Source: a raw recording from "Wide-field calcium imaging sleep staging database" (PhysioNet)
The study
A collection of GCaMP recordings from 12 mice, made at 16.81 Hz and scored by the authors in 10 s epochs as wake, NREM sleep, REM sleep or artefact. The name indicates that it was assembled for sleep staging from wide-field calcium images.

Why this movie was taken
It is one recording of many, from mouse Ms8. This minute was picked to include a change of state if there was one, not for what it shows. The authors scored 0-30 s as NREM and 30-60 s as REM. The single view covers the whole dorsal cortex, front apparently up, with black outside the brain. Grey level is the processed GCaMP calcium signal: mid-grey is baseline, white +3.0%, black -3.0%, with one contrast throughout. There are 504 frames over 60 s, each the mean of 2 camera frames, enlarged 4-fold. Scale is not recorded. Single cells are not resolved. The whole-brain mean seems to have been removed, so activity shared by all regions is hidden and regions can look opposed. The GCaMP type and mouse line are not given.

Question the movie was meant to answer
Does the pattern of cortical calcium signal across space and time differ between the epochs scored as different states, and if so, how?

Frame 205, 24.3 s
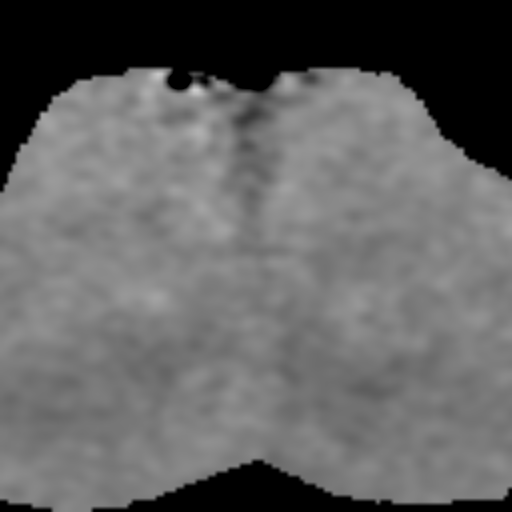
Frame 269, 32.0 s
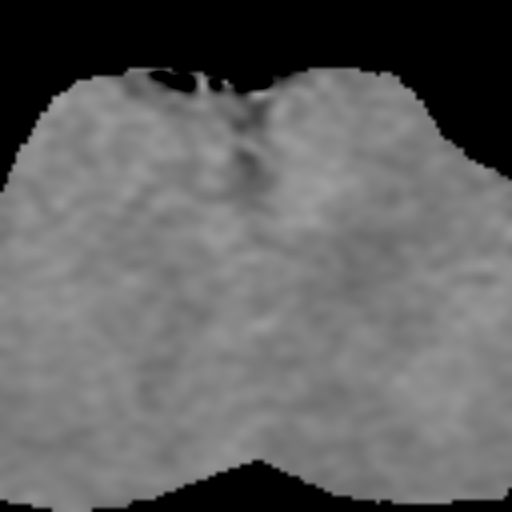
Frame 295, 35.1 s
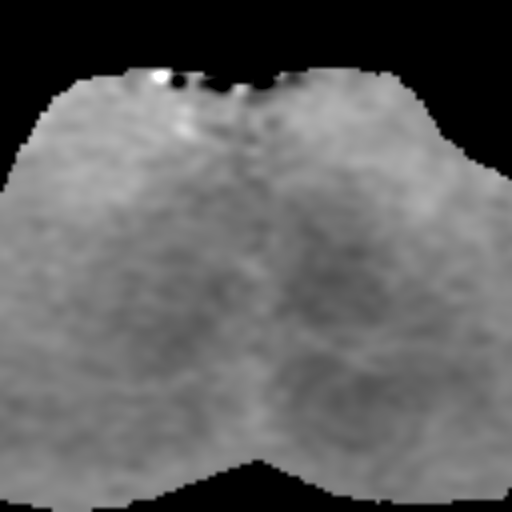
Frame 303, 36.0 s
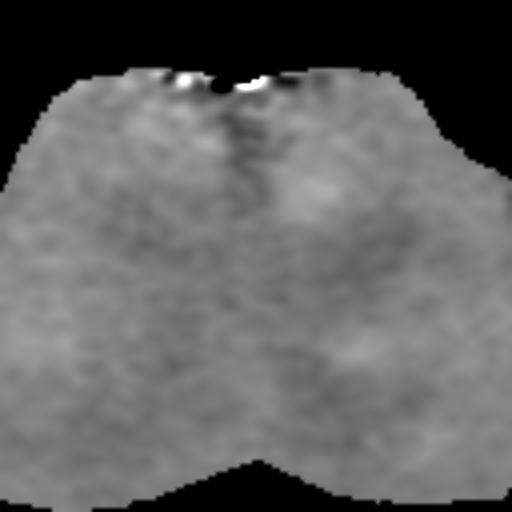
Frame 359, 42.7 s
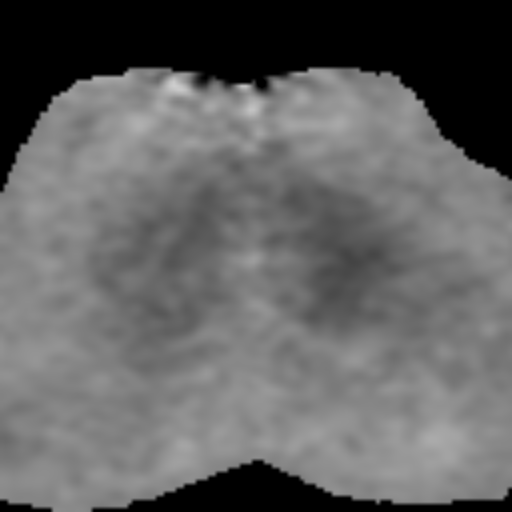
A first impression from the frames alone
The REM-like layout is built in regional steps that start before and finish long after the scored switch. Seen: retrosplenial cortex becomes less low from about 18 s, sensorimotor cortex steps down near 26 s, the retrosplenial high becomes steady from 41-42 s, and visual and flanking retrosplenial cortex join near 54 s. Nothing abrupt happens at 30 s. Established: other mice show the posterior-high, sensorimotor-low pattern becoming commoner in the 20 s before REM [PMC9653484]. Inference: areas may enter REM-like activity at different times, or slow blood-volume change may produce a similar sequence.

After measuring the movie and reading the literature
Dream-sleep pattern builds gradually, not in clear steps
As this mouse passed into REM sleep, its brain-surface calcium pattern changed over about 40 seconds, but clear steps could not be told from gradual drift and a fixed order of brain areas was not shown in two other transitions.

When a mouse passes from NREM into REM sleep, its dorsal cortex is known to take on a layout with high retrosplenial and visual and low sensorimotor signal. The first reader proposed that this layout is assembled area by area, in steps, beginning before and ending long after the scored switch at 30 s.

The decisive tests, EEG and EMG alignment, haemoglobin and a retained brain mean, cannot be run here. Two that could went mostly against the claim. First, steps: drift plus slow noise gives equally good step fits in eight of nine regions; only the right retrosplenial flank differs (p=0.007). The test finds injected steps in 96% of runs for retrosplenial and 64% for sensorimotor regions, and does find steps in 4 of 7 regions of a second mouse. Second, order: the flank-after-sensorimotor lag is near zero in that second mouse and unstable in another transition of this mouse. Even here it reverses from +15.7 to -8.1 s when the fitting window ends at 40 s.

What is seen is a long, uneven build-up. Resemblance to the final map climbs from -0.17 to 0.09, 0.39 and 0.81, with nothing special at 30 s. The reader's dates near 26, 42 and 54-55 s are recovered; the 18 s date partly marks the end of a NREM event, and left visual cortex does not join at 54 s.

In favour of unequal timing, by 28-40 s sensorimotor cortex had made 49-74% of its change and the retrosplenial flanks 17-24% (p=0.03-0.08, a contrast picked afterwards). That ranking survives 27 window choices. It remains one transition of three.

The simplest reading is the known gradual approach to REM with passing events on top. In other mice REM-like and opposing patterns alternate in NREM, and REM-like ones rise linearly in the last 20 s before REM (PMC9653484). What would be new is only the unequal timing. Scoring in 10 s epochs means the change at 26 s may be the transition itself (inference).

Processing could have contributed. Removing the mean forces regions to oppose and hides who leads; the 60 s excerpt cuts the build-up off, which alters every fraction-completed figure; and blood volume rises slowly over this period (PMC7758068; in rats, strongly in retrosplenial cortex, PMC6299136). Averaging two camera frames cannot create changes lasting tens of seconds. The cause is untested. The record has no such analysis.

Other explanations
1. Slow blood-volume change left in, or produced by correction and mean removal (about 20% as main cause; more likely a contributor). For: total haemoglobin rises slowly from 45 to 75 uM across NREM-to-REM and arterioles keep dilating for about a minute in mouse REM; in rats REM amplification is among the strongest in retrosplenial cortex. Against, weakly: the late increases are bilateral area-shaped patches rather than vessel-shaped. No haemoglobin channel, so not testable here. 
2. Area-by-area REM entry in a fixed order (about 4%). For: unequal progress in this clip. Against: near-zero lag in Ms2, unstable lag in fc6, and a lag that changes sign with the window even here. 
3. Staggered entry whose order varies between transitions (about 10%). Not excluded; needs many transitions aligned to EEG and EMG, which are not in the movies. 
4. Mean-removal coupling: removal must force some regions down as others rise, so who leads cannot be read without the mean. It alone does not produce different time courses unless the hidden mean or local weights change.

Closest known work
Nearest: PMC9653484 (opened by passages; figures not seen). Same: mouse cortex-wide calcium imaging with global signal removed; retrosplenial and visual high, motor low in REM; REM-like states rise linearly over the 20 s before REM; captions of Fig. 6a,b,d indicate this time course is plotted. Different: one whole-map score (PC1REM); no region-by-region timing in the passages read. Left as new: only the possible unequal timing of areas, in one transition. 
PMC7758068 (opened by passages): slow haemoglobin rise across NREM-to-REM; no order of areas for calcium. 
PMC6299136 (opened by passages): rat functional ultrasound; REM hyperaemia with a thalamus, hippocampus, cortex sequence; not an order among dorsal cortical areas at REM entry. 
PMC8219679 (not opened, abstract only): hippocampus-retrosplenial theta coupling in phasic REM. 
PMC9636919 (not opened, abstract only): hippocampus and neocortex in differing sleep states in humans.

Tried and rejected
Slow-wave content as an EEG substitute to date the transition: the 0.5-1.5 Hz spatial SD falls near 38-42 s here but is noisy and shows no clean fall in fc6 or Ms2, so it was not used. Single-change dates in short windows: retrosplenial dates move between 18-20 and 39-42 s. Bootstrap intervals for change times are narrow but assume steps, so they are not evidence for steps. Anterior midline and frontal lateral fits were uninformative. Tests that could not be run: haemoglobin, EEG theta and EMG alignment, retained mean, the recording beyond this minute. A last literature search was refused at the limit.

